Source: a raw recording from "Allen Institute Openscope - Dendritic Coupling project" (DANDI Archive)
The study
The collection was made to test predictive coding ideas, asking whether coupling between distal apical dendrites and cell bodies of pyramidal neurons depends on how well visual input matches predictions. Mice were habituated to Gabor sequences and natural movies, whose patterns were violated in later sessions.

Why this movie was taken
It is one recording of many, not chosen for what it shows, with movies in their habitual forward direction. Awake head-fixed female mouse 647715 (Rbp4-Cre;Camk2a-tTA;Ai93, 140 days), free to run on a wheel; lateromedial visual area. GCaMP6f in layer 5 pyramidal neurons brightens as calcium rises with activity. Two planes at once: left, nominal 30 µm, aimed at apical dendrites; right, nominal 370 µm, aimed at cell bodies. A bright cell can ghost at the same spot in the other panel. Clip 0 to 39.56 s, 135 frames, about 0.3 s apart: 6.8 Hz raw, 2 averaged per frame, then smoothing and a 3-frame running mean, so fast events are blurred. Motion-corrected by the authors; fixed contrast set separately per panel; scale not recorded. Stimuli: 'worms' 0.8–9.8 and 10.8–19.8 s, 'Touch of Evil' 20.8–29.8 s, 'flower' 30.8–39.6 s, blank between. Mean running speed 2–3 cm/s at about 8–12 and 24–28 s, otherwise about 0.

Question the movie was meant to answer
When and where does calcium change in each plane during familiar movies, and do changes in the two planes coincide?

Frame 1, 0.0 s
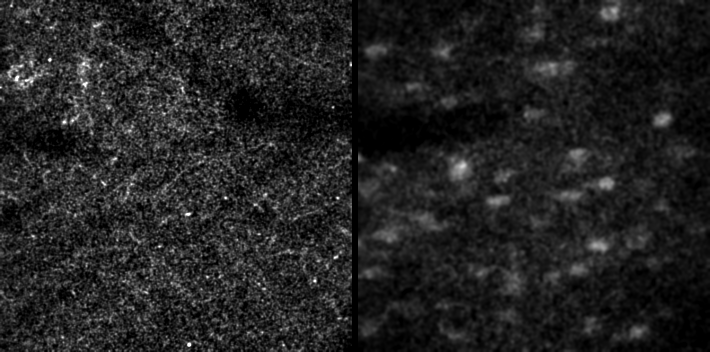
Layer 5 pyramidal neurons span the cortical depth. Each cell body sends an apical dendrite up to a branched tuft near the pial surface, where, as known from other work, long-range feedback arrives, while much of the feedforward and local drive lands nearer the soma. Somatic spikes can travel back up the dendrite, and tuft calcium spikes can promote bursts, so the two compartments may act together or separately. GCaMP6f reports calcium in both, and familiar movies will test when each is active and whether they coincide. The planes need not contain the same neurons' parts, so coincidence here is a population measure.

The mouse is at rest before a blank screen. In the deep plane a few dozen scattered cell bodies stand out from dim neuropil, a few distinctly brighter; this could be recent firing or simply higher indicator expression, which one frame cannot separate. The superficial plane holds fine, thin processes and scattered puncta, with a brighter cluster near one edge, consistent with tuft branches cut by the optical section, though isolated specks may be noise. Dark bands, partly matching in both planes, are probably blood vessels or their shadows. No widespread synchronous activation is evident, so this serves as a provisional baseline.

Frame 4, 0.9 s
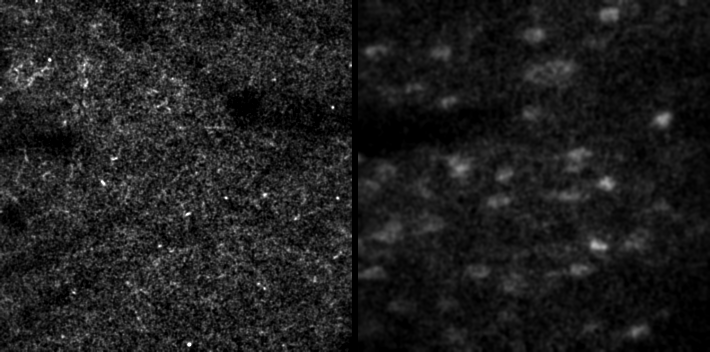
The layer 5 population is mostly quiet to the end of the blank, and calcium falls in a small group of cells rather than rising. The bright cell body beside the deep vessel fades stepwise and has lost more than half of its excess brightness by 0.9 s, while a diffuse patch among the deeper-plane cells and a few fainter patches dim with it. Most other somata hold steady, so this group was probably active together shortly before, and pumps are now removing its calcium; its initial brightness was activity more than high expression. One cell body near the edge of the deep plane becomes brighter and more compact, and small changes of outline elsewhere leave room for a slight focal shift.

In the tuft plane, the background softens and a few thin processes stand out briefly, with no broad dendritic event to match the somatic decline. The 'worms' movie began only at 0.8 s, after the fading was under way, so it did not cause the decline. What was shown before the clip is not recorded, so the cells could have been answering the end of an earlier movie.

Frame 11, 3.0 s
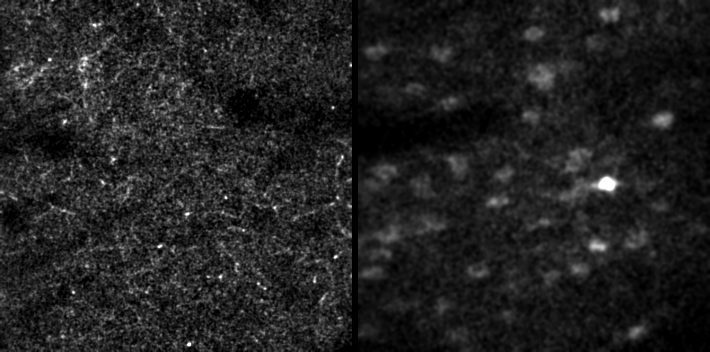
One layer 5 neuron now fires strongly, about 1.5 s into 'worms', while most of its neighbours stay near baseline. Its cell body holds steady until 1.8 s, is clearly brighter by 2.4 s and reaches the display ceiling by 2.7 s, so its peak cannot be read. Calcium that climbs this fast probably reflects a spike burst entering through voltage-gated channels. The resting mouse rules out running as the cause, but one event cannot separate a response to a movie feature from spontaneous firing. The cell beside the vessel keeps fading, consistent with continued calcium clearance.

Over the same 2.4 to 3.0 s, several thin tuft branches become more distinct, some near opposite edges of the plane and one in the brighter region. Somatic and dendritic calcium therefore rise together, but sparsely. The branches do not lie at the active soma's mirrored position, so ghosting is unlikely; whether they belong to that neuron is unknown. A diffuse deep patch also becomes rounder, so a small focal shift may contribute.

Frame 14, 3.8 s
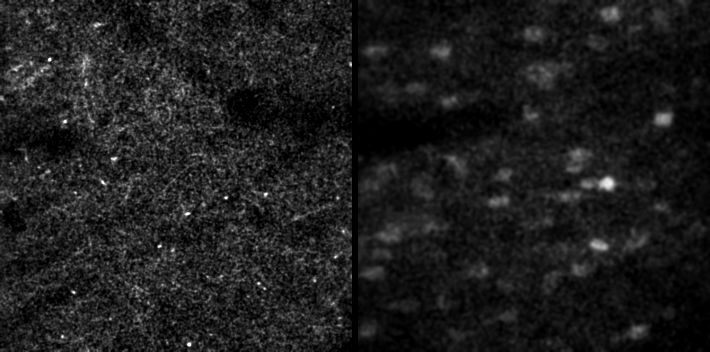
The strongly firing layer 5 neuron stops adding calcium faster than it clears, so its burst has probably ended or slowed. Its soma stays at the display ceiling through 3.2 s, then the saturated area shrinks, and by 3.8 s the cell is dimmer but still the brightest. Pumps and exchangers, with calcium buffering, probably set this decline, slowed by GCaMP6f unbinding and averaging. Beside it, a faint streak brightens into a compact spot that peaks at 3.5 s as the burster is already fading: probably a neighbouring cell with its own brief activity, though a proximal process is possible.

The tuft branches that stood out at 3.0 s vanish in a single step by 3.5 s, leaving a thin process near one edge and persistent puncta. They were bright for just the three samples that the running mean would make from one brief flash of about 0.3 s, so their own decay cannot be read. The dendritic signal was therefore shorter than the somatic one. This fits brief shared activity, and the steady puncta argue against a large focal change. 'Worms' continues with the mouse still, and no population-wide response appears.

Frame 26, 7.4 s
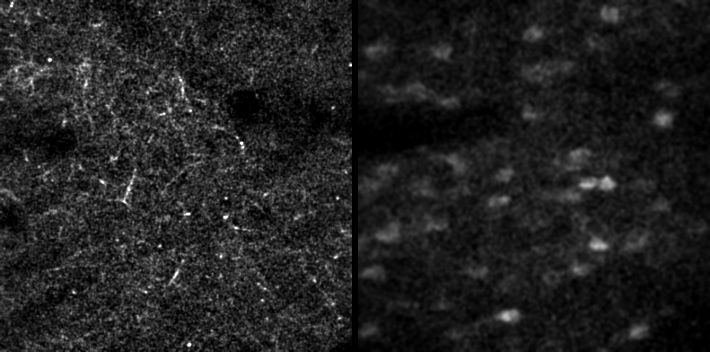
A second burst of layer 5 activity arrives about 6.5 s into 'worms', and this time dendritic calcium rises sharply too. For about 3 s the population stays quiet while the earlier bursting soma slowly dims. One soma near the deep plane's edge then emerges from background by 6.8 s and is bright by 7.4 s. The compact spot beside the earlier burster also brightens, which favours a separate neuron over a focal change.

Between 6.8 and 7.4 s several separated, thin tuft-plane processes light up, one apparently forked and others beaded. Most somata and persistent puncta barely change, so calcium entry explains this better than focal shift. Back-propagating spikes or local dendritic spikes could both be responsible, and some beaded pieces might be axons. The first soma apparently leads, but shared identity is unproven. The branches do not mirror the active somata. Running begins only around 8 s, so pre-movement arousal competes with a visual cause.

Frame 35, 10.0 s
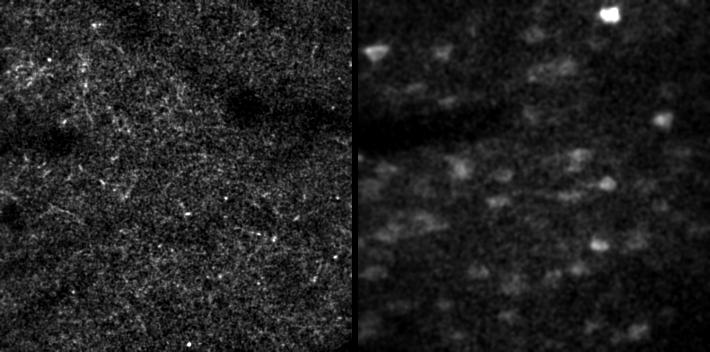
Somatic activity passes to other layer 5 neurons as the dendritic event ends in two different ways. The forked branch and several short tuft processes hold through 7.7 s and are gone in one step by 8.0 s, as expected of a single flash of about 0.3 s widened by the running mean. The beaded process near the superficial vessel instead fades gradually until about 8.9 s, as calcium clearance would. The soma near the deep plane's edge rises a second time to 8.6 s and then dims, so it outlasts the flash because it fires again as well as clearing slowly.

One central soma brightens by 8.0 s, peaks at 8.6 s and falls. A distant neuron then rises by 8.9 s and sits at the display ceiling from 9.2 to 10.0 s, while an edge soma and the cell beside the deep vessel brighten by 10.0 s. In the tuft plane a haze at the distant neuron's mirrored spot is probably its ghost; otherwise only a few short segments appear, so this strong somatic event lacks a comparable dendritic one. The cell's tuft may lie outside the sampled plane, so this does not prove uncoupling.

Running began around 8 s, yet most somata barely change, which argues against a uniform locomotor gain. 'Worms' ended at 9.8 s, so the last rises could be offset responses.

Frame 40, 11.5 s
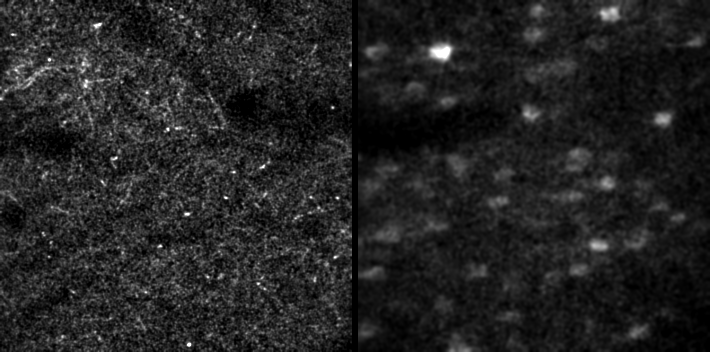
Layer 5 activity keeps passing from neuron to neuron, and several cells become active together in the blank after 'worms'. The cell beside the deep vessel and the patches that were fading when the clip opened brighten again, peak at about 10.3 to 10.6 s and subside by 11.2 s. Their rise begins within a few tenths of a second of the movie's end, which suggests an offset response, although running overlaps. An edge soma peaks at 10.3 s, and the soma at the tip of the deep vessel rises from 10.3 s, stays bright from 10.6 to 11.2 s and is fading by 11.5 s. These rises begin in the blank, so the second 'worms' onset at 10.8 s did not start them. Another soma, above that vessel, begins rising around 11.2 s and saturates at 11.5 s, soon enough after onset to be visual, but running continues.

In the tuft plane, a thin process in the brighter cluster strengthens by 11.2 s, and more branches emerge by 11.5 s, including one beside the superficial vessel. This coincides with the last somatic rise, and the elongated shapes argue against ghosting. Shared identity is unproven.

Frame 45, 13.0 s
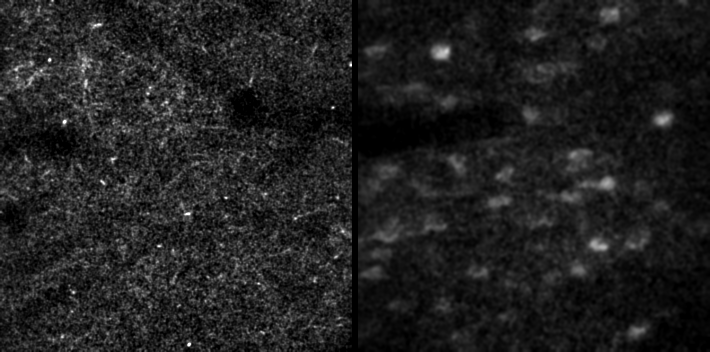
The latest layer 5 burst ends and the population moves into calcium clearance, again with thin dendrites clearing before the soma. The neuron above the deep vessel peaks around 11.8 to 12.1 s, with faint stubs at its edge that are probably calcium-filled proximal dendrites. It dims after 12.4 s and is well below the ceiling by 13.0 s. The vessel-tip soma also keeps fading, and no other soma fires as strongly, although 'worms' continues.

Tuft-plane activity peaks at 11.8 s, when scattered short segments and puncta in several places are bright beside the branch near the superficial vessel. That branch is near background by 12.4 s, with the soma still bright. The long process in the brighter cluster breaks into shorter pieces, but a neighbouring upright segment persists. A haze from the bursting soma's ghost falls on that same area, so the upright segment is not good evidence about this cell.

Running ends around 12 s. By 12.7 to 13.0 s the compact spot beside the early burster is brightening again. It did the same at 2.7 to 3.0 s, the matching moment of the first 'worms', so renewed firing of that cell, perhaps driven by the movie, explains it better than a postural focal shift.

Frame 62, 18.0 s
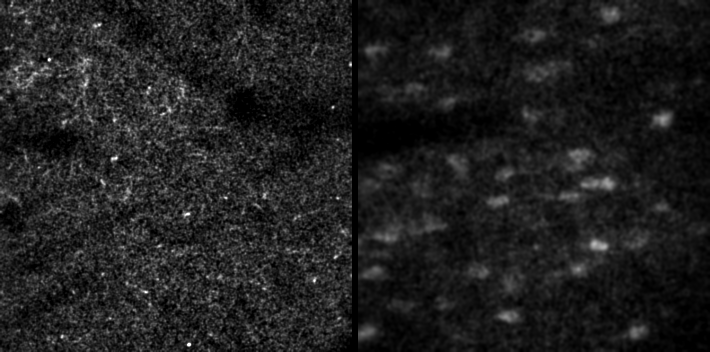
Layer 5 cells and tuft-plane processes now repeat, at the same moments of 'worms', part of what they did in the first showing. The compact, ring-shaped cell beside the early burster peaks at 13.6 s and again at 17.4 s, as it had at 3.5 and 7.7 s. The lower-edge soma fires from 16.8 s and peaks at 17.4 s, as it had at 7.4 s. In the tuft plane the same beaded process near the superficial vessel, with several short segments elsewhere, lights up from 16.8 to 17.4 s, matching 7.1 to 8.3 s. The showings start 10 s apart, and in both planes the activity patterns match best at that delay. The mouse is still throughout, so movie content is the likeliest driver, though two showings are few.

Other activity does not repeat. The neuron above the deep vessel bursts again by 14.5 to 15.1 s and an edge soma brightens at 15.4 s, although the matching moments of the first showing were quiet. The early burster stays silent, and the forked tuft branch that flashed at 7.4 s does not return.

A corner soma also rises from 17.1 to 17.7 s. By 18.0 s the beads are mostly gone while the somata are still fading. The shared timing links beads and somata to the same movie moment, not to one neuron, and the beads may be axonal boutons.

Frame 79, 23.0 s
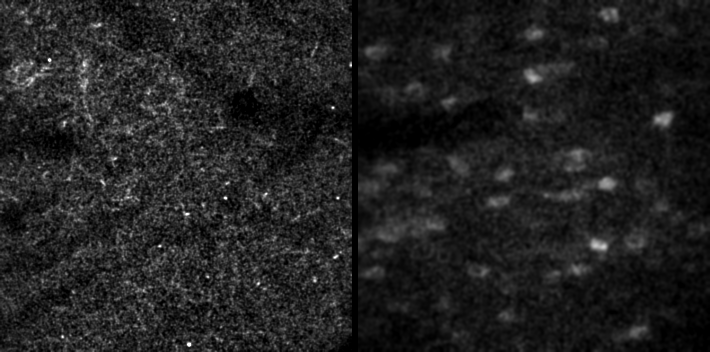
Layer 5 activity subsides through the end of 'worms' and the blank, then returns sparsely after 'Touch of Evil' begins at 20.8 s, with the two planes out of step. Two somata near the deep plane's lower edge and the compact spot beside the early burster lose calcium by about 19.8 to 20.7 s. One of the patches that lit up after the first 'worms' brightens again, more weakly, at 20.1 to 20.4 s. The mouse is still this time, which favours an offset response over running. The new movie evokes no population-wide response; two separated somata brighten only modestly at 21.3 s and then fade.

From 21.6 to 22.1 s the beaded process near the superficial vessel lights up again, together with a long curved process. The two somata that had been active with the beads in both 'worms' showings stay near baseline, which weakens the case that the beads belong to either of them. Both processes are nearly gone by 23.0 s, when a compact soma brightens at one end of a diffuse patch above and beyond the deep vessel's tip. The thin processes could be locally active dendrites, tufts of neurons outside the deep plane, or, for the beads, axons. The upright tuft segment shows no clear change. Running has not begun, though pre-movement arousal could compete with a visual cause.

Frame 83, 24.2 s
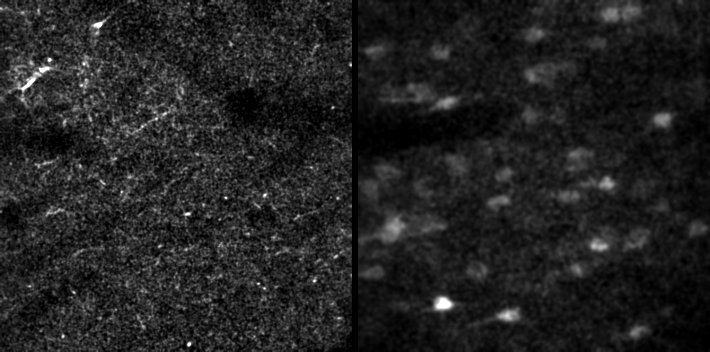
Layer 5 activity now builds in both planes as running approaches, with the most widespread overlap so far. Near the deep plane's lower edge, two neighbouring somata that were faint at 23.3 s brighten by 23.6 s, and one reaches the ceiling by 23.9 s. Both show thin extensions, probably calcium-filled proximal dendrites. By 24.2 s a soma beside the deep vessel and part of a diffuse patch brighten too, while the soma beyond the vessel's tip fades.

The strongest tuft-plane rise trails slightly. A thick branch in the brighter cluster and a short process near the edge intensify at 23.9 s and further by 24.2 s, as a long, thin, beaded process emerges. None mirrors the active somata, but frame averaging makes the lag uncertain, and shared identity remains unproven.

The first rises slightly precede nominal running onset, so arousal or motor preparation competes with 'Touch of Evil' as a cause. The upright tuft segment fragments and some somata change outline, so a postural focal shift may contribute, though stable neighbouring cells suggest it cannot explain the largest rises.

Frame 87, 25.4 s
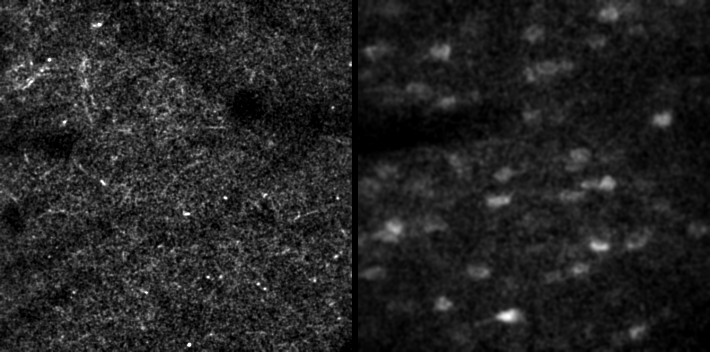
As running gets under way, layer 5 activity moves to another neuron while the shared somatic and dendritic event winds down. The soma within the diffuse patch at the deep plane's edge bursts by 24.5 s and stays at or near the display ceiling through 25.1 s. The lower-edge soma that had saturated is meanwhile clearing calcium, but its neighbour rises again by 25.4 s, so the cells are not driven in unison.

In the tuft plane, the long beaded process is gone by 24.8 s. The thick branch and the short process peak at 24.5 to 24.8 s, among the strongest dendritic signals so far, and break into fainter pieces by 25.4 s. Their activity overlaps both somatic bursts, so timing alone cannot assign them to either cell.

The patch soma drops abruptly between 25.1 and 25.4 s and then fades more slowly. A brief burst passing out of the three-sample running mean gives just such a step followed by a tail, and the quiet somata do not change together, so calcium entry and clearance explain it without a focal shift. Most somata change little, again arguing against a uniform locomotor gain.

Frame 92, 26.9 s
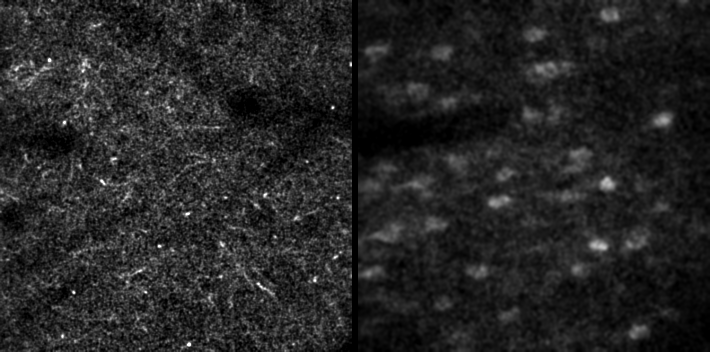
As the mouse runs, two more layer 5 neurons fire briefly alongside the lower-edge cell, and then the cell bodies return toward baseline as thin tuft-plane processes light up. The lower-edge soma peaks at 25.7 s, and a central soma and the neuron above the deep vessel both rise to a peak at 26.0 s, the central one to about twice its earlier brightness. The lower-edge and upper cells drop sharply by 26.3 s, while the central soma dims more gradually. Near-simultaneous brief firing, widened and then released together by the running mean, accounts for the shared step; other somata barely change, so a focal shift is not needed. The shared rise fits arousal or running acting on a few cells, but a movie cause is equally possible. The patch soma keeps fading and does not rebound, so its burst has ended.

At 26.9 s a long, thin process brightens in the tuft plane, with a shorter segment and a faint curved one elsewhere. The only new somatic partner is a cell beyond the deep vessel's tip that is just beginning to brighten. The processes could be locally active dendrites, tufts of sampled or unsampled neurons, or branches briefly in focus. Running and 'Touch of Evil' overlap here, leaving the cause open.

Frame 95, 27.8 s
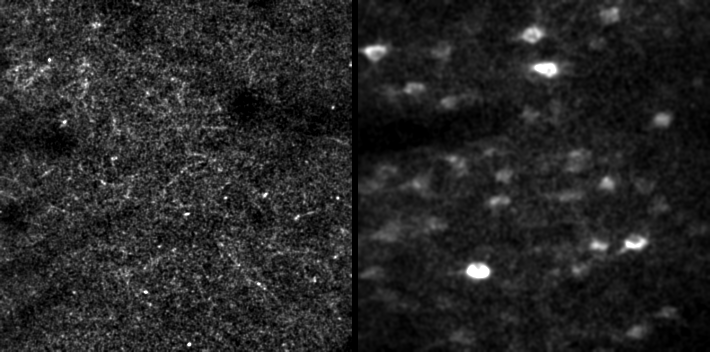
Several layer 5 neurons now fire in quick succession, in the broadest somatic activation so far, as a brief dendritic event overlaps its start. The soma at one end of the diffuse patch beyond the deep vessel's tip rises by 27.2 s and saturates by 27.5 s. A lower soma and another near the far edge follow by 27.5 s, and two upper cells by 27.8 s. Dark centres in some of these cells fit nuclear exclusion of GCaMP6f, and a stub on one is probably a proximal dendrite. Many neighbours stay steady, so spike-driven calcium entry explains this better than a focal shift.

The tuft plane's long process, curved process and short segment stay visible through 27.5 s, the short segment ending in one step by 27.8 s and the long process fading more slowly. Averaging makes them simultaneous with the first soma and, at most, a few tenths of a second ahead of the others, too little to show that dendritic input promoted the firing. From 27.5 s a diffuse glow grows at the lower soma's mirrored spot and follows its brightness, so it is probably a ghost; the thin short segment beside it appeared earlier and is a separate process. 'Touch of Evil' and late running both remain possible drivers.

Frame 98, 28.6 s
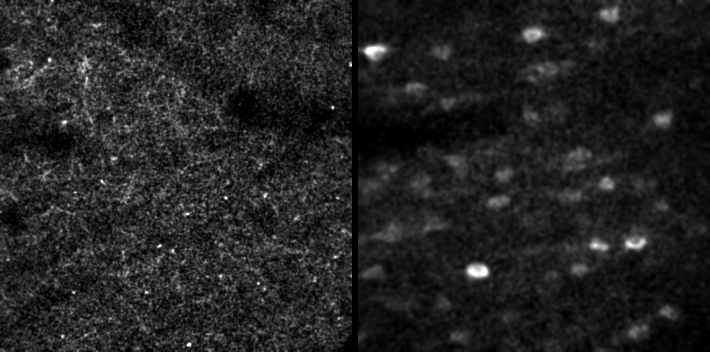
The layer 5 volley breaks up as its neurons clear calcium on different schedules. The patch soma beyond the vessel's tip dims first: by 28.0 s it has left the ceiling and shows a dark, probably nuclear, centre, and by 28.6 s it has almost merged into its patch. The lower soma and two upper cells stay near peak through 28.3 s before easing, one of the upper cells falling faster, while the far-edge soma dims only modestly. Longer firing or a larger calcium load probably prolongs these signals. Because neighbours hold steady, a focal shift alone cannot explain the patch soma's fall.

The tuft plane's long and curved processes linger faintly to about 28.0 s and are largely gone by 28.3 s, so dendritic calcium overlapped the somatic peak but ended sooner. The glow left at the lower soma's mirrored spot tracks that soma and is probably its ghost, not a surviving dendrite. The upright segment is no brighter than before, and no new tuft event accompanies the end of running at around 28 s.

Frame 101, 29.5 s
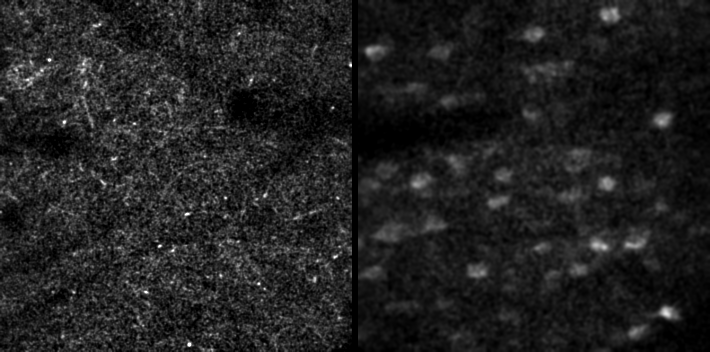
The layer 5 volley gives way to calcium clearance, while a different cell body starts to fire with the mouse again at rest. The lower soma drops below the ceiling in steps from 28.9 s and is only modestly bright by 29.5 s; the two upper cells and the far-edge soma also fade. A decline spread over about a second fits calcium removal plus GCaMP6f unbinding, and steadier neighbours argue against focus alone. Near the lower far corner, a soma brightens by 29.2 s and further by 29.5 s, probably from new spikes. A soma below the deep vessel brightens more weakly.

In the tuft plane, the upright segment persists, and by 29.5 s a short, thin process appears toward the far edge, with a fainter one beside the superficial vessel. Neither mirrors the corner soma, so ghosting is unlikely, but shared identity is unknown. These small rises precede the movie's end at 29.8 s, so they are not offset responses; late 'Touch of Evil' content, post-running state or spontaneous firing remain possible.

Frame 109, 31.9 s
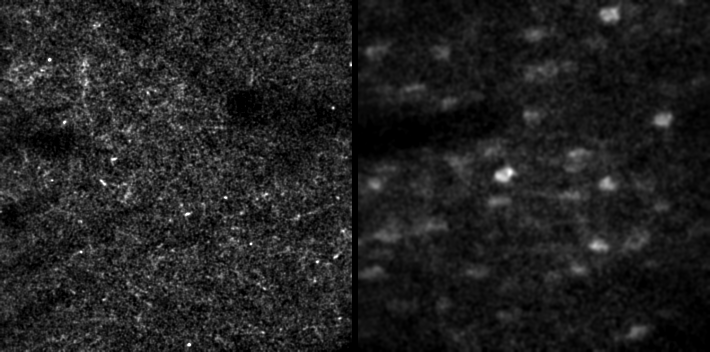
Layer 5 activity falls through the blank, then one neuron fires strongly after 'flower' begins at 30.8 s, with two others starting to rise beside it. The corner soma peaks at 29.8 s with a thin extension, probably a proximal dendrite, is much dimmer by 30.4 s and almost gone by 31.0 s. Its neighbour stays steady, so calcium clearance after the burst explains this better than focus. Its decline follows the end of 'Touch of Evil', so lost visual drive is possible, but the burst may simply have ended. Residual calcium from the earlier volley also falls in other somata. The patches that lit up after each 'worms' stay dark in this blank.

A central soma then brightens slightly by 31.6 s and reaches the display ceiling by 31.9 s, about a second into 'flower'. An edge soma climbs over the same time, and the distant neuron that had saturated at 9 to 10 s starts to brighten at 31.9 s. Three separate cells rising soon after onset with the mouse still suggests visual drive, but one showing cannot exclude spontaneous firing.

In the tuft plane, the thin process toward the far edge fades after 30.4 s and the upright segment persists. No clear dendritic event accompanies the central burst, though its tuft may be unsampled.

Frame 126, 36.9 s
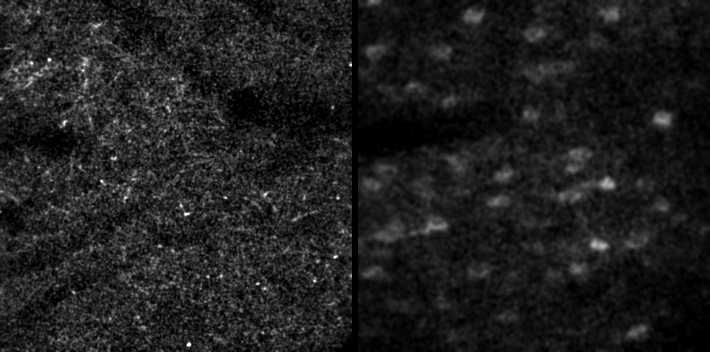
Layer 5 activity passes between neurons during 'flower', and a strong somatic burst is followed by a distinct, brief dendritic event. The central soma peaks at 32.2 s and is back near baseline by about 34 s. The upper and edge somata that had begun to rise peak at 32.5 s and fade by about 33.7 s. The early burster of the first 'worms' then fires again: its soma reaches the ceiling by 33.1 s, holds until 34.2 s and clears slowly to baseline by about 36.3 s. A cell that answers at some moments of both movies fits a visual neuron with several preferred features, but it stayed silent in the second 'worms', so its firing is not reliable.

In the tuft plane, a short process near the superficial vessel appears by 32.8 s. At 33.7 to 34.2 s a long, thin, partly beaded process and several short ones join it, roughly half a second after the soma rose, and are largely gone by 34.8 s, again before the soma. The long process does not mirror that soma, but a glow at the soma's mirrored spot is probably its ghost. Shared identity is unproven and some beads could be axonal.

By 36.0 to 36.9 s another upper soma emerges, and part of a diffuse patch sharpens with a thin extension. New firing or a small focal shift could explain these. The mouse is still, so running is not the driver, but movie-evoked and spontaneous activity remain inseparable.

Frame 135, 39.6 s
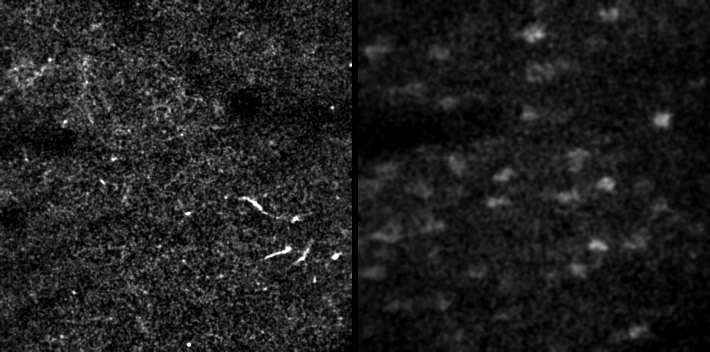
A cluster of tuft-plane processes produces a dendritic calcium signal as strong as the one at 24.2 to 24.8 s, with only a modest somatic rise alongside it. First, somatic activity subsides: the upper soma that had just emerged fades by 37.8 s, and the patch-edge soma and its thin extension dim over the same second, with calcium clearance and perhaps a small focal shift both contributing.

A few faint segments appear in one region by 39.0 s; at 39.3 s several smooth, thick processes there jump to the display ceiling, and they are brighter still at 39.6 s. Their shape and shared onset suggest dendritic branches, perhaps of one tuft, filled by a local calcium spike or back-propagating burst. In layer 5 cells of primary visual cortex, tuft transients are usually shared across the tuft and rarely lack a somatic partner (PMC6974354), so an unsampled parent cell that also fired is the likelier reading. Persistent puncta do not brighten similarly, and no strongly active soma mirrors them, arguing against focus or ghosting.

Another upper soma brightens by 39.6 s, but shared identity is unproven. The mouse is still and 'flower' is only just ending, so running and an offset response are unlikely; visual and spontaneous causes remain open. The clip stops before any somatic follow-up or dendritic decay.

